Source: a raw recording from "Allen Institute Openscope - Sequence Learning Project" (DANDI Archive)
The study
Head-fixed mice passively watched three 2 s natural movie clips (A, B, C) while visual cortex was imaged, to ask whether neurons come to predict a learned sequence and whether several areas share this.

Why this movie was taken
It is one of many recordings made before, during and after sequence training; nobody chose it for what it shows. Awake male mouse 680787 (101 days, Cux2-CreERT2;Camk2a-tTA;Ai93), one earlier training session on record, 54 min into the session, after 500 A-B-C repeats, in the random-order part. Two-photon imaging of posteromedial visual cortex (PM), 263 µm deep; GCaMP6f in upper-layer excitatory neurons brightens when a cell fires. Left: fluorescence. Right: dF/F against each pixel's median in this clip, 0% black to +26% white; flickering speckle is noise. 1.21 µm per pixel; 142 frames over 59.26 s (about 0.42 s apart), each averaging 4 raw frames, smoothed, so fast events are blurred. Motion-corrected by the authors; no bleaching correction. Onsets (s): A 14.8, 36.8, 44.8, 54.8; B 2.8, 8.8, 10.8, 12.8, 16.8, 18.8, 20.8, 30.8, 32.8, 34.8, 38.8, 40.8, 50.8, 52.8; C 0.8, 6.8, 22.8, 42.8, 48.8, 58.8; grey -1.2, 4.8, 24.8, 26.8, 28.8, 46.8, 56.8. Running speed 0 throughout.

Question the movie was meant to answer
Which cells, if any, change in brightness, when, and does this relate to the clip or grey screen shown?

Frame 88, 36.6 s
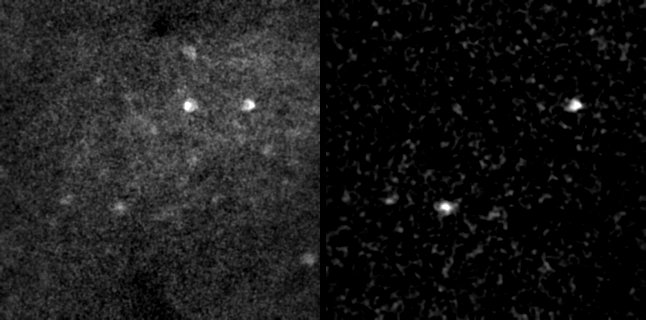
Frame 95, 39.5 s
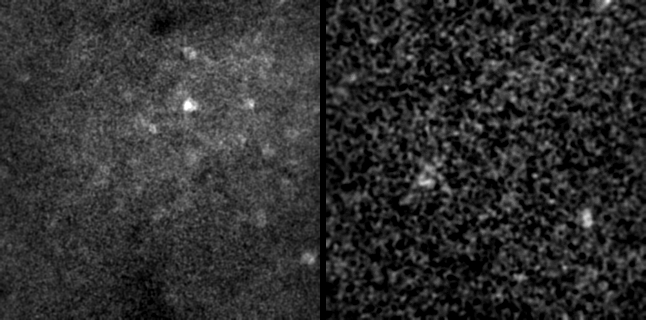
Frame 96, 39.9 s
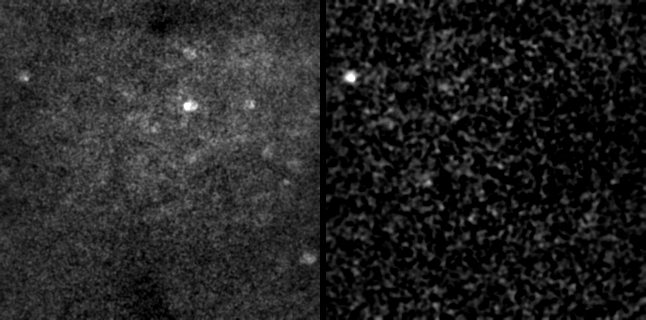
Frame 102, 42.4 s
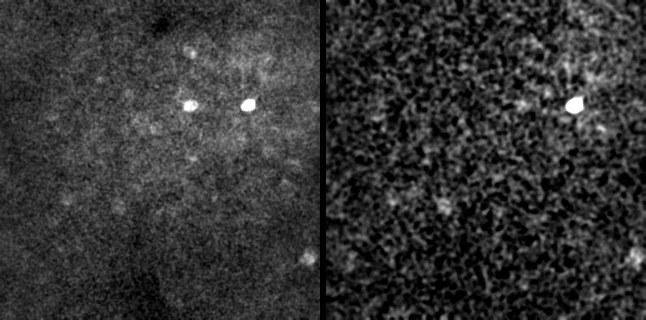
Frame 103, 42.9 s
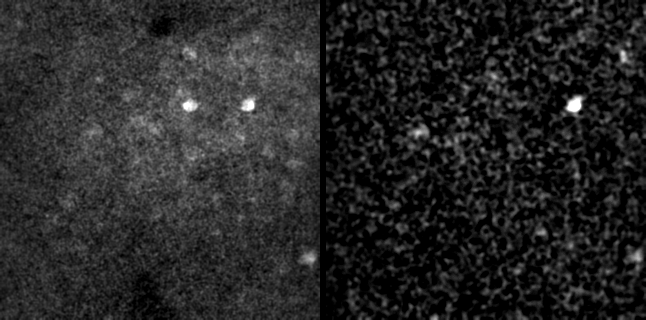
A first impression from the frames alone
A three-cell group recurs: the same trio is up late in two repeated Bs, and one member then fires strongly in C. At 36.6 s the right-hand neuron saturates while two lower-left somata are up, one strongly and one faintly. By eye, the same three positions are up again at 42.4 s, in dF/F and raw fluorescence. The faint outer lower-left soma then becomes very bright at 43.7 s in C. The notes treated that burst as a possible C response, but its rise was already present in B at 42.4 s, so C cannot have started it. Co-activity of distant cells may reflect a recurring ensemble or shared late-B drive; this is inference. The lower-left pair is not evident when the right-hand neuron saturates at 20.2 s, so the coupling is not fixed.

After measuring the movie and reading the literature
Three distant cells briefly light together twice
Three nerve cells roughly 65 to 250 micrometres apart in a mouse's visual cortex brightened together late in 2 of 14 showings of one film clip, faintly the second time; two of them tended to fire late in that clip anyway, so a fixed team of cells is not shown.

The question was whether three cells in posteromedial visual cortex form a recurring group. First, what could not be settled: the whole session, the raw frame rate, pupil and crosstalk between imaging planes were not available, and the one later movie of the same field did not show the trio (0 of 1).

The coincidences are real: 2 episodes, in 2 of 14 B showings. At 35.7-36.6 s the right-hand cell is at z 6-10, the inner lower-left cell reaches 16 and the outer one 3-4. At 42.4 s they are at 10.0, 4.5 and 3.6, against a 99th centile of 2.6 and a maximum of 4.0 in cell-free discs. The outer patch is the same soma in both episodes and in its later burst; the inner match at 42.4 s is marginal. Motion and whole-field brightening do not explain it. Averaging of four raw frames could make firing in sequence look simultaneous.

Whether the trio is a unit is not decided. Defined by the first episode and tested on the rest, the second is unlikely by chance (p 0.007). Yet 16% of shuffles of 55 active cells contain some recurring triple, the movie does not stand out among others, and each cell also fires without the others. The simplest account is that two of the three share a late-B tendency: the inner cell in 4 of 4 events and the right-hand cell in 6 of 10 peaks here and 3 of 5 nine days later, each p about 0.03 uncorrected. Stricter thresholds and time-shift tests for the right-hand cell miss significance, and the outer cell shows no such tendency (2 of 3, p 0.35). Chance and a true ensemble stay open. A broad population event at 42.4 s, which I first favoured, is not supported: only 3 of 107 other discs are up. The cause is untested.

One claim of the reader fails. The outer cell's bump at 42.4 s decays like an ordinary transient, and a separate, larger rise begins about 0.5 s into C. C remains possible as the trigger, though this happened in 1 of 5 full C showings.

The record describes the set-up only and no source paper was found. Co-active layer 2/3 groups seen in only one session are described in PMC8376248, and brief, variable movie episodes in PMC8397750. This is an ordinary, under-sampled example; only the instance is new. The full session would settle it.

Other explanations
1. Chance coincidence of sparse cells picked by eye. For: among 55 active cells, 16% of shuffles give a recurring triple (22% with 42 cells); outer has no late-B tendency. Against: held-out p 0.007. About 25%.
2. A true recurring ensemble of these three cells. For: trio defined on frames 84-90, tested on the rest, min-z 3.6 at frame 102, p 0.007; whole-clip episodes p 0.0005, B-trial shuffle p 0.004 and overlap p 0.005, all three after the fact. Against: held-out R-inner r 0.14 (p 0.10), inner-outer 0.04 (p 0.27); R-outer 0.46 stands but comes mostly from the C burst; each fires without the others (inner 12.6 s, R 20.2 s, outer burst without inner); not seen nine days later. About 15%.
3. Imaging artefact. Motion, gain and neuropil do not account for it; crosstalk between simultaneously imaged planes cannot be tested here. About 5%.
4. Lower-left patches are different cells: unlikely for outer, open for inner at 42.4 s only.

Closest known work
Nearest: PMC8376248 (opened passages): ensembles of co-active layer 2/3 neurons in mouse visual cortex, spontaneous and evoked, tested against shuffles; some stable over weeks, others transient, in one session only. Same: distributed co-active cells and loss on a later day. Differs: 5 min sessions, 81 ms frames, a significance filter; here two coincidences in one minute, in PM, with natural clips. What is left as new is only this example.
PMC8397750 (opened passages): V1 layer 2/3 responses to repeated natural movies are brief episodes with precise timing (about 0.6 s) and variable across trials, with gain unstable across weeks. Same: would give late-B coincidence on some trials only. Differs: V1, 30 s movie, GCaMP6s.
PMC5519560 (abstract only): coherent neuropil modulation across visual cortex; concerns background, not somata.
PMC10849505 (abstract only): sequence learning in V1 layer 2/3; its abstract mentions no such trio.

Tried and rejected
Whole-field gain: rejected. Motion: rejected. Different cells: rejected for outer. Broad population event at 42.4 s: weakened. Label permutation of R's late response (p 0.04; 0.16 nine days later) is contaminated by decaying transients and replaced by event counts; my first reading that all of R's rises fall in B was too strong, as 8 of 10 peaks do. Recurring triples in other movies, same pipeline: 10 in rec_16015384 (p 0.13), 5 in rec_16015632 (p 0.27), 0 in both same-mouse movies, 206 in rec_16015014 (null 97, below 1/60), so the measure can detect group co-activity; this movie has 1 (p 0.22). Lead and lag: R-inner equal at 0 and +1 frame, R-outer roughly symmetric near zero; 0.42 s frames cannot give an order. Averaging 4 raw frames may make sequential firing look simultaneous, and the one-minute excerpt limits every count.

